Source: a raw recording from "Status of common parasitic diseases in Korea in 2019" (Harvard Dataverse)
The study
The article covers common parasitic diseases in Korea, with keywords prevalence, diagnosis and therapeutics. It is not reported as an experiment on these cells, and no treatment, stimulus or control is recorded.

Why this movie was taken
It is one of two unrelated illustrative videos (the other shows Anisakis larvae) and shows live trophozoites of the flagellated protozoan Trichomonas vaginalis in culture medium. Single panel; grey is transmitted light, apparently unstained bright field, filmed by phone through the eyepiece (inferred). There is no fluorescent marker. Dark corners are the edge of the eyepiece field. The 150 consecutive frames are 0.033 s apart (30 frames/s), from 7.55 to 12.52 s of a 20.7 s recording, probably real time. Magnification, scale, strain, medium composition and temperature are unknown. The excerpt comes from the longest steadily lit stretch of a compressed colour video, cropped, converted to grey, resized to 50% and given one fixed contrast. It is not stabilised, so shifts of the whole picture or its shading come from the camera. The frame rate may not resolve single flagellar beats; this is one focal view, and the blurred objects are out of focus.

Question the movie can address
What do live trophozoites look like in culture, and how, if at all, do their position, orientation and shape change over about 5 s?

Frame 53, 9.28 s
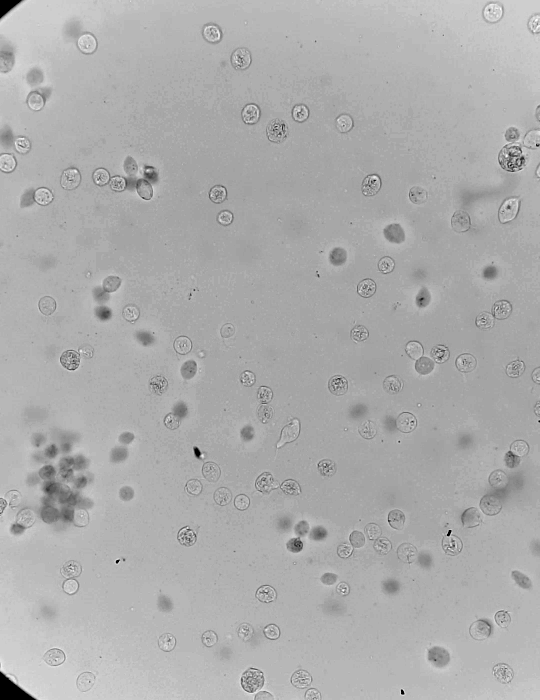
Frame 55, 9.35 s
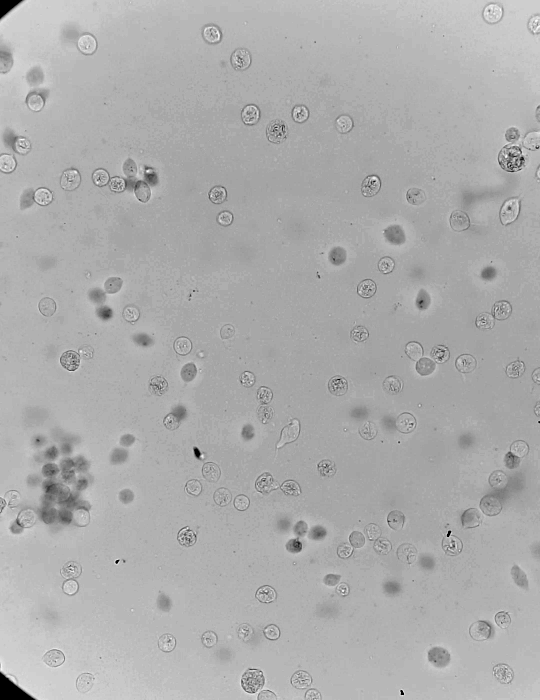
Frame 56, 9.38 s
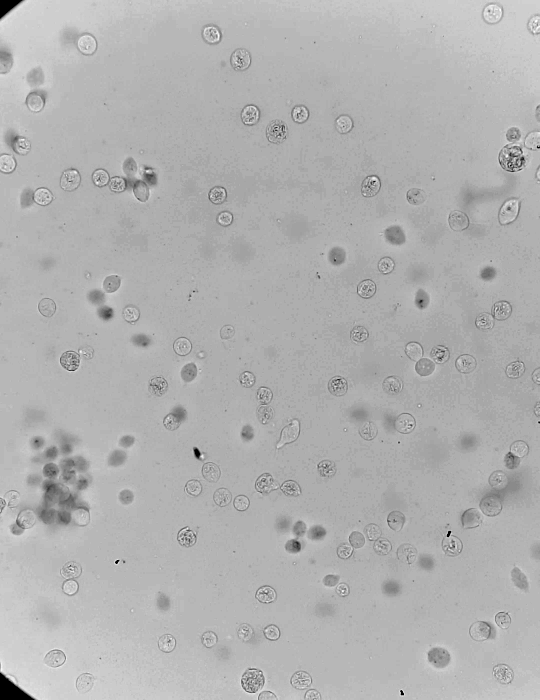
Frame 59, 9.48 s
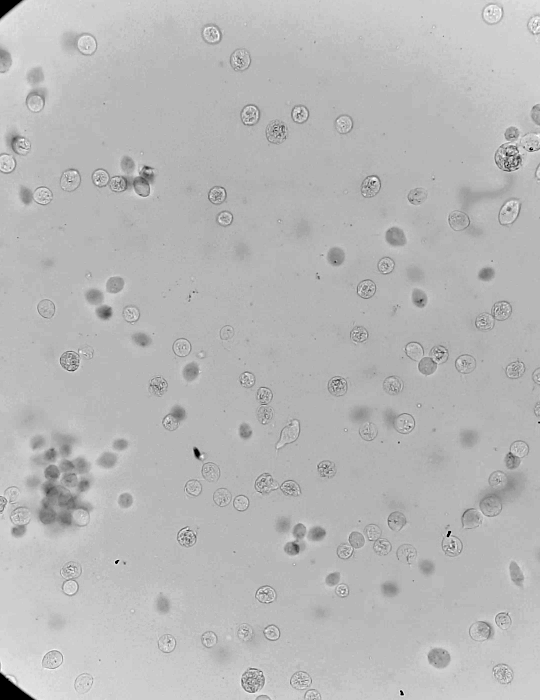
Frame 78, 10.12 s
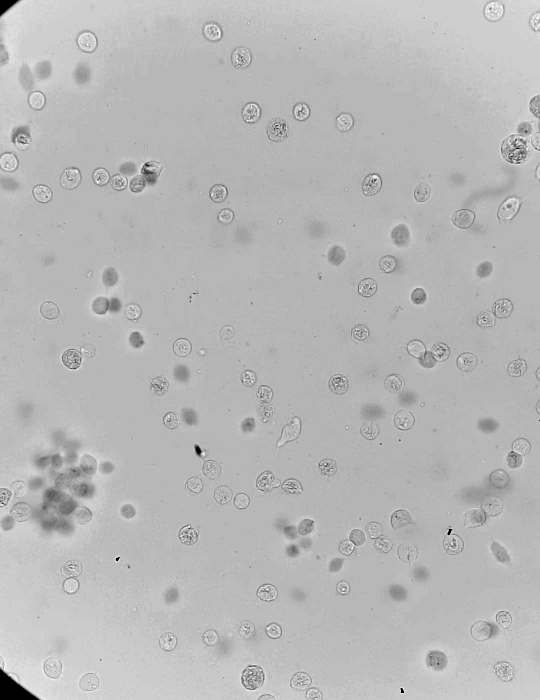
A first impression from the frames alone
Blurred swimmers repeatedly linger over or under settled cells instead of simply passing. Seen: one blurred cell stays within about a body length of the same focused neighbour from 9.28 s to about 12.1 s, moving from its side to behind it and out again. A second shadows a still cell in the upper left half from about 10.4 s to the end. A third overlaps a settled cell near the lower rim around 10.95-11.35 s and is still close at 12.1 s. A dark cell travels to the teardrop cell and overlaps it from about 11.2 s to 12.52 s. The notes treated these one by one as passing at another depth. Inference: the shared pattern could be brief docking, through sticky surfaces, flagellar contact or thin tethers, or trapping of a swimmer near an obstacle. Chance overlap in a crowded field remains possible.

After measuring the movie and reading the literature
Slow blurred parasites overlap settled cells, perhaps by chance
Five blurred Trichomonas cells really do overlap settled ones, but across 52 tracked loose cells the visits were no longer than at nearby random spots, so a general habit of lingering is not shown, although docking by a few cells could have been missed.

Trichomonas vaginalis swims with flagella and also settles on surfaces and clumps. In this phone-filmed culture, sharp cells lie still in the focal plane while darker, blurred cells wander. The first reader noticed five blurred cells that seemed to linger at settled neighbours and suggested docking, tethers or trapping. Contact itself cannot be tested here: there is one focal view, no depth and no replicate.

The overlaps are there. After removing camera drift, all five come within 18 px, about one cell width, of the named settled cell, and four of five for at least 0.8 s. One stays within 21 px for 3.4 s. The cell near the lower rim crosses slowly from one side to the other; the one at the teardrop only arrives at about 12.0 s, later than stated.

Is this more than slow cells in a crowded picture? I ran the reader's own test on 52 loose tracks and 69 settled cells. The claimed longer stay did not appear: visits average 0.88 s against 1.04 s at nearby random positions, 15 visits last a second or more against 13, and cells are as fast near settled cells as away (ratio 0.98). Six visits last 1.7 s or more, against six expected. Mobile cells move at about 17 px/s, less than a cell width per second, so merely crossing a neighbourhood takes about 1.7 s. Loose cells also hold their place far from marked settled cells, though my track filter favours that comparison.

Several results go the other way. There are more visits than expected (46 against 31-32, P 0.004-0.018). If I keep every still track lying on a settled cell, time spent near settled cells is raised (0.30 against 0.19, P 0.010). These extra tracks are faint and probably the settled cells' own flicker, but that is inference.

The test also has limits. Simulated docking was detected when 15 of 15 close encounters were frozen and in 15 of 20 trials with 8 of 15, but in only 2 of 20 with five and none with three. So a strong, common habit of docking is unlikely; docking by a few cells, perhaps one of the five named, remains untested.

Adhesion between these parasites is known: clumps and cytonemes (PMC10270686), monolayers and clusters (PMC10747464). The dataset record mentions only movement of trophozoites; the article could not be found. The best reading is projected overlap of slow wanderers, with no mechanism shown. This is a weak lead, not a finding.

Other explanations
1. Real sticking or tethering by a minority of cells, including one or two of the five named, about 15%. For: lower central cell within 21 px for 3.4 s; the test cannot see 5 or fewer docks. Against: in 3 of 5 cases the offset swings widely and no thread is visible; the near/far speed ratio is 0.98.
2. Weak attraction, or patchiness shared by both populations, raising encounters but not dwell, about 12%. For: visit count. Against: at R = 12 px the excess is small (22 against 18, P 0.26).
3. Hydrodynamic or obstacle trapping, about 5%. Against: no longer visits on average; the same confinement occurs in open medium. Flow was not measured.
4. Drift, compression or repeated frames, about 3%: they do not create the overlaps, but linking errors could alter individual visit lengths.
Separate, not a test of the claim: two other dark cells keep company with focused neighbours for all 150 frames, near (514,456) and near (424,357). They may be joined or late in division, but neither was seen to arrive.

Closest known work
PMC10270686 (nearest; passages opened): T. vaginalis forms clumps at high density, with cytonemes joining neighbouring cells by SEM, and live video of filaments. Same: parasite-parasite contact in culture without host cells. Differs: the passages read give no dwell time of a loose cell at a settled one. What is left as new here: only a null dwell measurement in one movie.
PMC10747464 (passages opened): firmly adhered monolayers and fragile floating clusters. Same: settled cells plus loose clusters. Differs: ultrastructure, no encounter kinetics in the passages read.
PMC12423643 (search entry only): surface dwell times of swimming bacteria and archaea; other organisms, solid walls.
PMC8630684 (search entry only): extra-axonemal structures in trichomonad flagella; no dwell data seen.

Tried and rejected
A first null that shifted the whole settled pattern 30-120 px gave excess time near cells (0.31 against 0.21, P 0.03). Three marks there coincided with tracked loose cells; they and a fourth doubtful mark were removed. With local shifts the excess was not significant (P 0.13); restoring the fourth mark gave P 0.10. Among 36 mobile tracks visits were if anything shorter (0.78 against 1.03 s, lower-tail P 0.047), but defining them by span biases against stuck cells. My exclusion of still tracks on settled cells was a possible bias: a symmetric null left visit length unchanged, no exclusion at all raised time near cells (P 0.010). Mean visit length proved an insensitive statistic: it missed even 8 docks in all 20 trials, and 15 docks gave P 0.16. Clumps, tight loose groups and debris were excluded; tracks break at overlaps; settled cells were marked by hand.

